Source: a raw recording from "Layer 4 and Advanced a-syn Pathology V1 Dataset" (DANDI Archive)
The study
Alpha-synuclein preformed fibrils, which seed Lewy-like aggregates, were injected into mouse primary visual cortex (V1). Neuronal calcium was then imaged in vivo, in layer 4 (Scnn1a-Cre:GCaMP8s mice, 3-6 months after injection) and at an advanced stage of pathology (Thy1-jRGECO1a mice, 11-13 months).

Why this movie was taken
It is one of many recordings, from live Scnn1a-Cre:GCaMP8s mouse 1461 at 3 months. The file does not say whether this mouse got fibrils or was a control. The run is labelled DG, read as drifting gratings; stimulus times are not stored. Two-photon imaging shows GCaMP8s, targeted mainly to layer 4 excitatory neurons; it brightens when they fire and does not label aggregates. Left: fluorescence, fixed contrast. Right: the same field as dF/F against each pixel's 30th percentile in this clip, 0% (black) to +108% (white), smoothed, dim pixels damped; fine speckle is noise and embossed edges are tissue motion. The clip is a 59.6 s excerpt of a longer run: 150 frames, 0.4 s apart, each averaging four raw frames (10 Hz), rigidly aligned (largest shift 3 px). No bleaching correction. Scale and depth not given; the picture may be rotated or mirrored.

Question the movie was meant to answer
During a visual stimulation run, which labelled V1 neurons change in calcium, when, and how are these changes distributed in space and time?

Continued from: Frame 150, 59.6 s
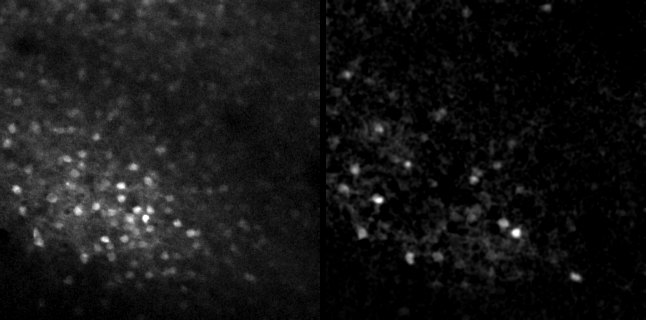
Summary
Labelled V1 neurons, mainly layer 4 excitatory cells, relay thalamic visual input. Their spikes admit calcium, which brightens GCaMP8s, so activity appears as transient rises in somata, processes and neuropil. Over 59.6 s the population stayed sparsely active, and the active set kept changing. The main diffuse rises over labelled tissue came at 1.2–2.0, 13.6–14.0, 33.2–33.6, 45.2–46.0, 47.6–48.8 and 58.4 s, several followed by strong firing in a few cells; the broadest recruitment was at 48 s. Some neurons joined these rises repeatedly, such as a left-margin cell at 1.6, 33.6, 48.4 and 58.8 s. Others fired on their own schedule, probably by repeated spiking: a marginal cell to about 10 s, a flank cell at 26.4–29.2 s, an upper-margin cell in bouts near 32.8, 36, 40.4 and 44.4 s, and a bright cluster neuron at 52.4–53.2 s. Field-wide lows at 18.8–20.4, 30.4–32.0, 38.4–39.6, 51.2–52.0 and 54.4–56.4 s cost quiet somata less contrast than background, and the fine pattern usually stayed in register. A loss of light is therefore unlikely; a shared lull in neuropil activity is plausible, though focal shifts are not excluded. No lasting trend in activity is clear.

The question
This movie answers it partly. It shows which neurons change and when: cluster and distant cells at 0.0 s, marginal neurons with processes at 14.0–14.4 s, a left-margin neuron at 33.6 s, a flank-side group from 45.6 to 49.6 s and scattered cells at 59.6 s. Active cells are spread through the dense cluster, its margins and sparse tissue; neighbours sometimes fire together but often follow opposite courses. Diffuse rises overlap this selective firing. The movie cannot show that gratings caused any event, or reveal orientation preference, because stimulus times are missing; a spontaneous-activity run from the same mouse shows field-wide swings of similar size, so such rises do not require a grating. Motion, possible focus shifts and clipping limit counts and amplitudes, and treatment effects cannot be judged.

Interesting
1. Processes of a marginal neuron brighten with its soma, then fade first (1.2–2.4, 9.2–10.4, 14.0–14.4 and 34.0–34.4 s). Thin dendrites may clear calcium faster, or later spikes may invade them less. Confidence in the order is moderate to high, because the tissue was still for the 2.4 and 10.4 s fades; confidence in the cause is low. Faster volumetric imaging with a calcium-insensitive reference label would test it.

2. Diffuse rises recur at irregular intervals, some near tissue motion, and a few neurons join most of them while others ignore them. They could be arousal- or movement-linked input that biases which cells fire, or grating onsets; neuropil in V1 is known to fluctuate coherently across the field (PMC5519560, layer 2/3). Confidence in shared activity is moderate where labelled tissue clearly exceeds sparse tissue (1.6, 14.0, 45.6 and 58.4 s), lower where the rise is nearly even (37.6 s). Aligning with stimulus times, running and pupil size, plus axial motion correction, would separate these.

3. Among the brightest neurons, one never rises more than about 25% above its baseline, yet its equally bright neighbour becomes strongly active at 52.4–53.2 s. High baseline could reflect indicator level, raised resting calcium or frequent firing. Confidence in the cause is low. Calibrated calcium or lifetime imaging, targeted patch recording, and post-hoc alpha-synuclein staining of the same cells would help.

